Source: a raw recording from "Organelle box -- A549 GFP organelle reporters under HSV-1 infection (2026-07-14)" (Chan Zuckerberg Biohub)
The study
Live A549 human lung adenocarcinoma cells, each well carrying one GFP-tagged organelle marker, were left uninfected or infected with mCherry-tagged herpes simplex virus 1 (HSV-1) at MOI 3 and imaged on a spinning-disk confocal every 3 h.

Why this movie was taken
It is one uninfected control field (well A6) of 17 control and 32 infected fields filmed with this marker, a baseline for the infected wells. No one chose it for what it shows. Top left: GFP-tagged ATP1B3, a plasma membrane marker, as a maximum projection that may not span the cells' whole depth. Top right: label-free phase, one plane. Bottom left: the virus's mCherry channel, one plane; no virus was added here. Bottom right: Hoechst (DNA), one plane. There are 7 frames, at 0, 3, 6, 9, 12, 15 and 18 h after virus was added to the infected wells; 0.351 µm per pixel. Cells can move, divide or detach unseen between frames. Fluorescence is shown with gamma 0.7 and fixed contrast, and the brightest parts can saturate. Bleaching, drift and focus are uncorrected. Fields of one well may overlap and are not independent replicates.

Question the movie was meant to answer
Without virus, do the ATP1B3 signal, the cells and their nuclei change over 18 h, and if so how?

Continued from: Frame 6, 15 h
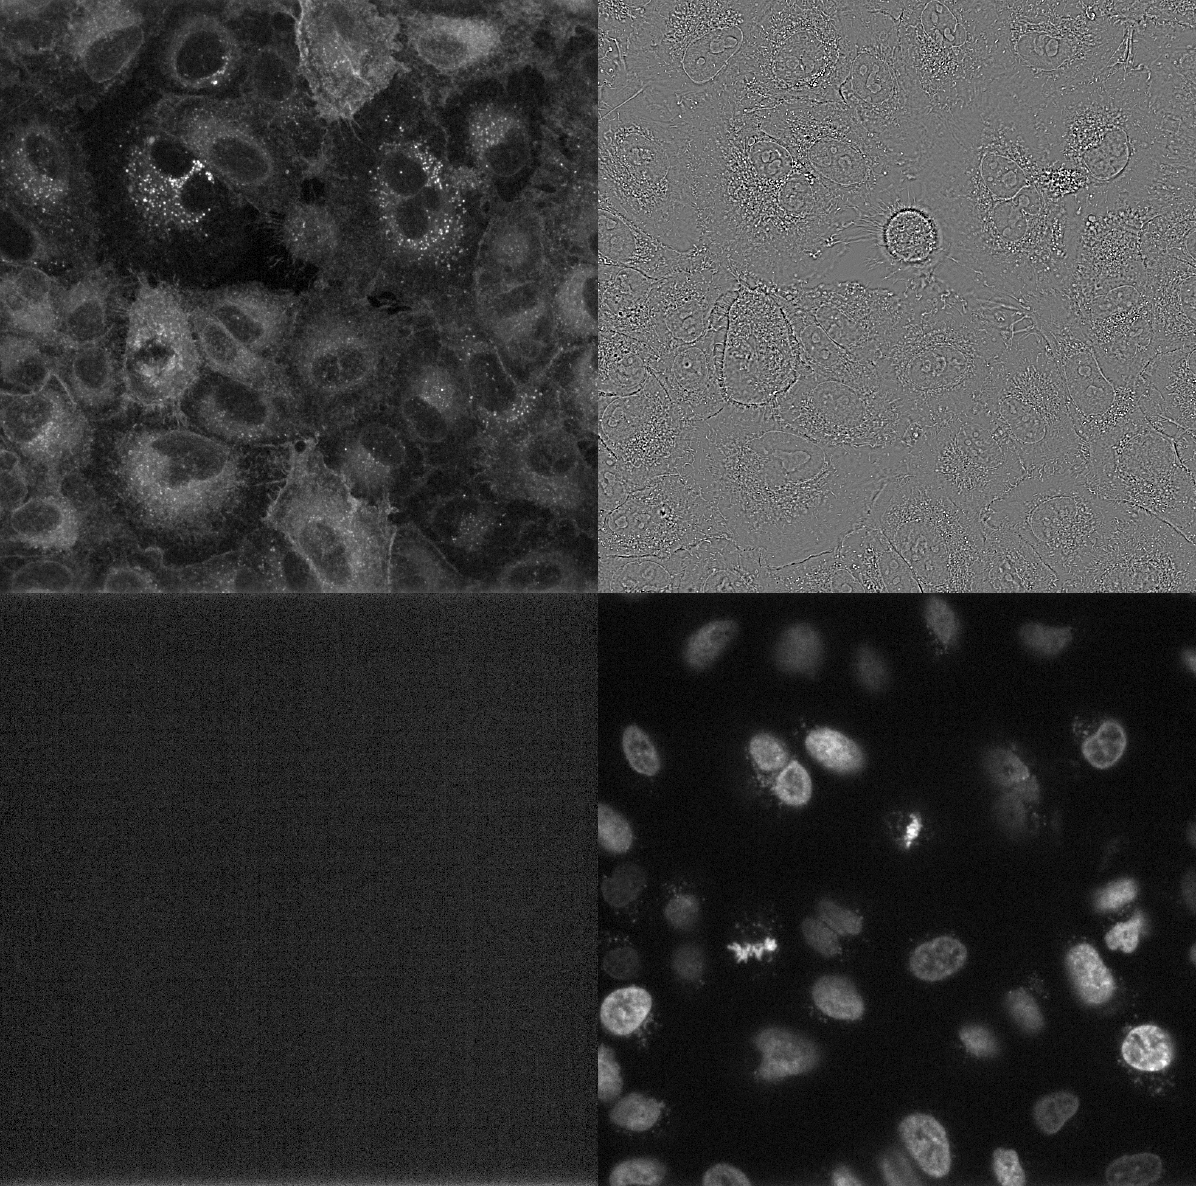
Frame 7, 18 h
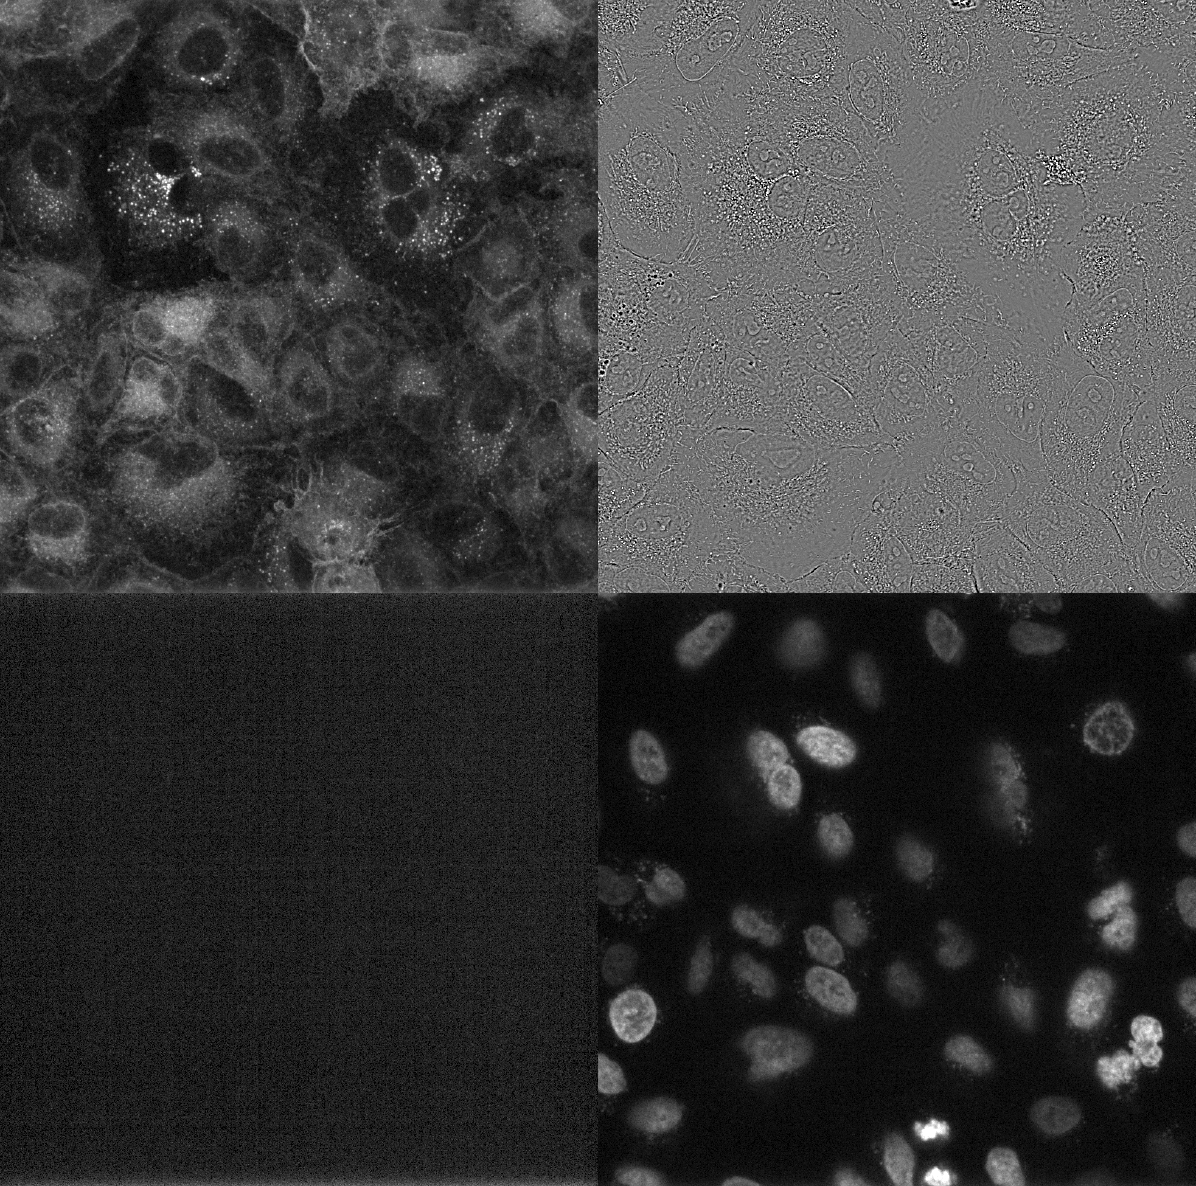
Both metaphase cells have completed division. Each plate is replaced by two small, decondensed nuclei on either side of its former long axis, as a spindle perpendicular to the plate would place them. The rounded cell's probable daughters lie about 30 µm apart and have flattened. The less rounded cell's probable daughters, about 18 µm apart, keep strong ATP1B3, likely inherited from their bright mother.

Near the bottom, the ruffled, ATP1B3-bright cell is now in late anaphase or telophase: two saturated chromatin masses lie at least 16 µm apart, with a line of ATP1B3 crossing between them where the cleavage furrow would form and retraction fibres at its margin. Near the centre, two smaller nuclei replace one, probably another division. The brightest nucleus at lower right has given way to two lobulated ones, probably daughters re-forming irregularly, though fragmentation is possible.

The probable multinucleate cells persist with dense puncta. Over 18 h, this uninfected sheet closed, migrated and divided; after an early fall between 0 and 3 h, its overall ATP1B3 signal stayed roughly level while varying with cell shape and division, and mCherry stayed at background.

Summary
Uninfected A549 cells maintained an attached epithelial sheet by spreading, crawling and dividing. From 0 to 9 h, edge cells crawled into the cell-free gaps, leaving only a slit, probably through actin-driven protrusion. Migration then continued: one bright-nucleus cell travelled about 105 µm net by 15 h, if it is the same cell throughout.

Division became evident here as the sheet filled. A condensed chromatin mass at 9 h was replaced by two nuclei at 12 h, when another cell was in anaphase and two or three more nuclei had probably given pairs. Two cells had metaphase-like plates at 15 h and paired daughter nuclei at 18 h, when a further cell was in late anaphase or telophase. Two other control fields already held mitotic figures at 0 h, so the late start is probably chance in one field.

ATP1B3, the Na⁺/K⁺-ATPase β3 subunit, marked borders and ruffles, a diffuse perinuclear pool that may include ER, and puncta that are probably endolysosomal. In other work, β subunits chaperone the α subunit to the surface, and assembled pumps can be retrieved by endocytosis (PMC8192048). Here the pattern changed as cells spread, rounded and divided.

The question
Partly answered. Without virus, cells and nuclei clearly changed: gaps closed (about 5% of the field at 0 h, 1% at 6 h, almost none at 9 h), cells moved, and divisions progressed (9–18 h). Visible nuclei rose from roughly 30 to the mid-40s through division, entry into the field and possibly better focus. Most stayed oval interphase nuclei.

Mean ATP1B3 over cells fell about 17% and bright-spot area halved between 0 and 3 h; both then stayed roughly level to 18 h, while puncta later intensified in a few cells. Three other control fields also lost bright-spot area by 6 h, with a smaller or later fall in mean signal, so an early decline needs no virus. Spreading, trafficking, bleaching and sampled depth cannot be separated, so any change in ATP1B3 amount remains unresolved; the later plateau argues against steady bleaching. The mCherry channel stayed at background. One field cannot represent all controls.

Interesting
1. Two probable multinucleate cells, one with paired nuclei and one with two large nuclei and a smaller third, had dense ATP1B3 puncta at 12–18 h and dim peripheries. They may have failed cytokinesis and retain pump in endolysosomes. Multinucleation is fairly likely; the link to trafficking is speculative. Membrane and LAMP1 labelling, surface-pump pulse-chase and comparison with mononucleate cells would test it.

2. Mitotic rounding varied: at 15 h one metaphase cell was round, while another stayed broad and oval, yet both gave paired nuclei by 18 h. Neighbour contact or adhesion might limit rounding; in other cells, mitosis weakens matrix adhesion but strengthens adhesion to neighbours (PMC10104879). The shape difference is clear, but its cause is unknown and could be stage. Imaging every few minutes with cortical and adhesion markers, at different densities, would help.

3. The brightest nucleus, with several times the typical Hoechst signal in its plane, gave way to two lobulated ones at 18 h. This could be normal nuclear reassembly, missegregation, perhaps in a polyploid cell, or fragmentation; confidence is low. H2B and lamin imaging, DNA-content measurement and a Hoechst-free control would distinguish these, including dye-related damage.

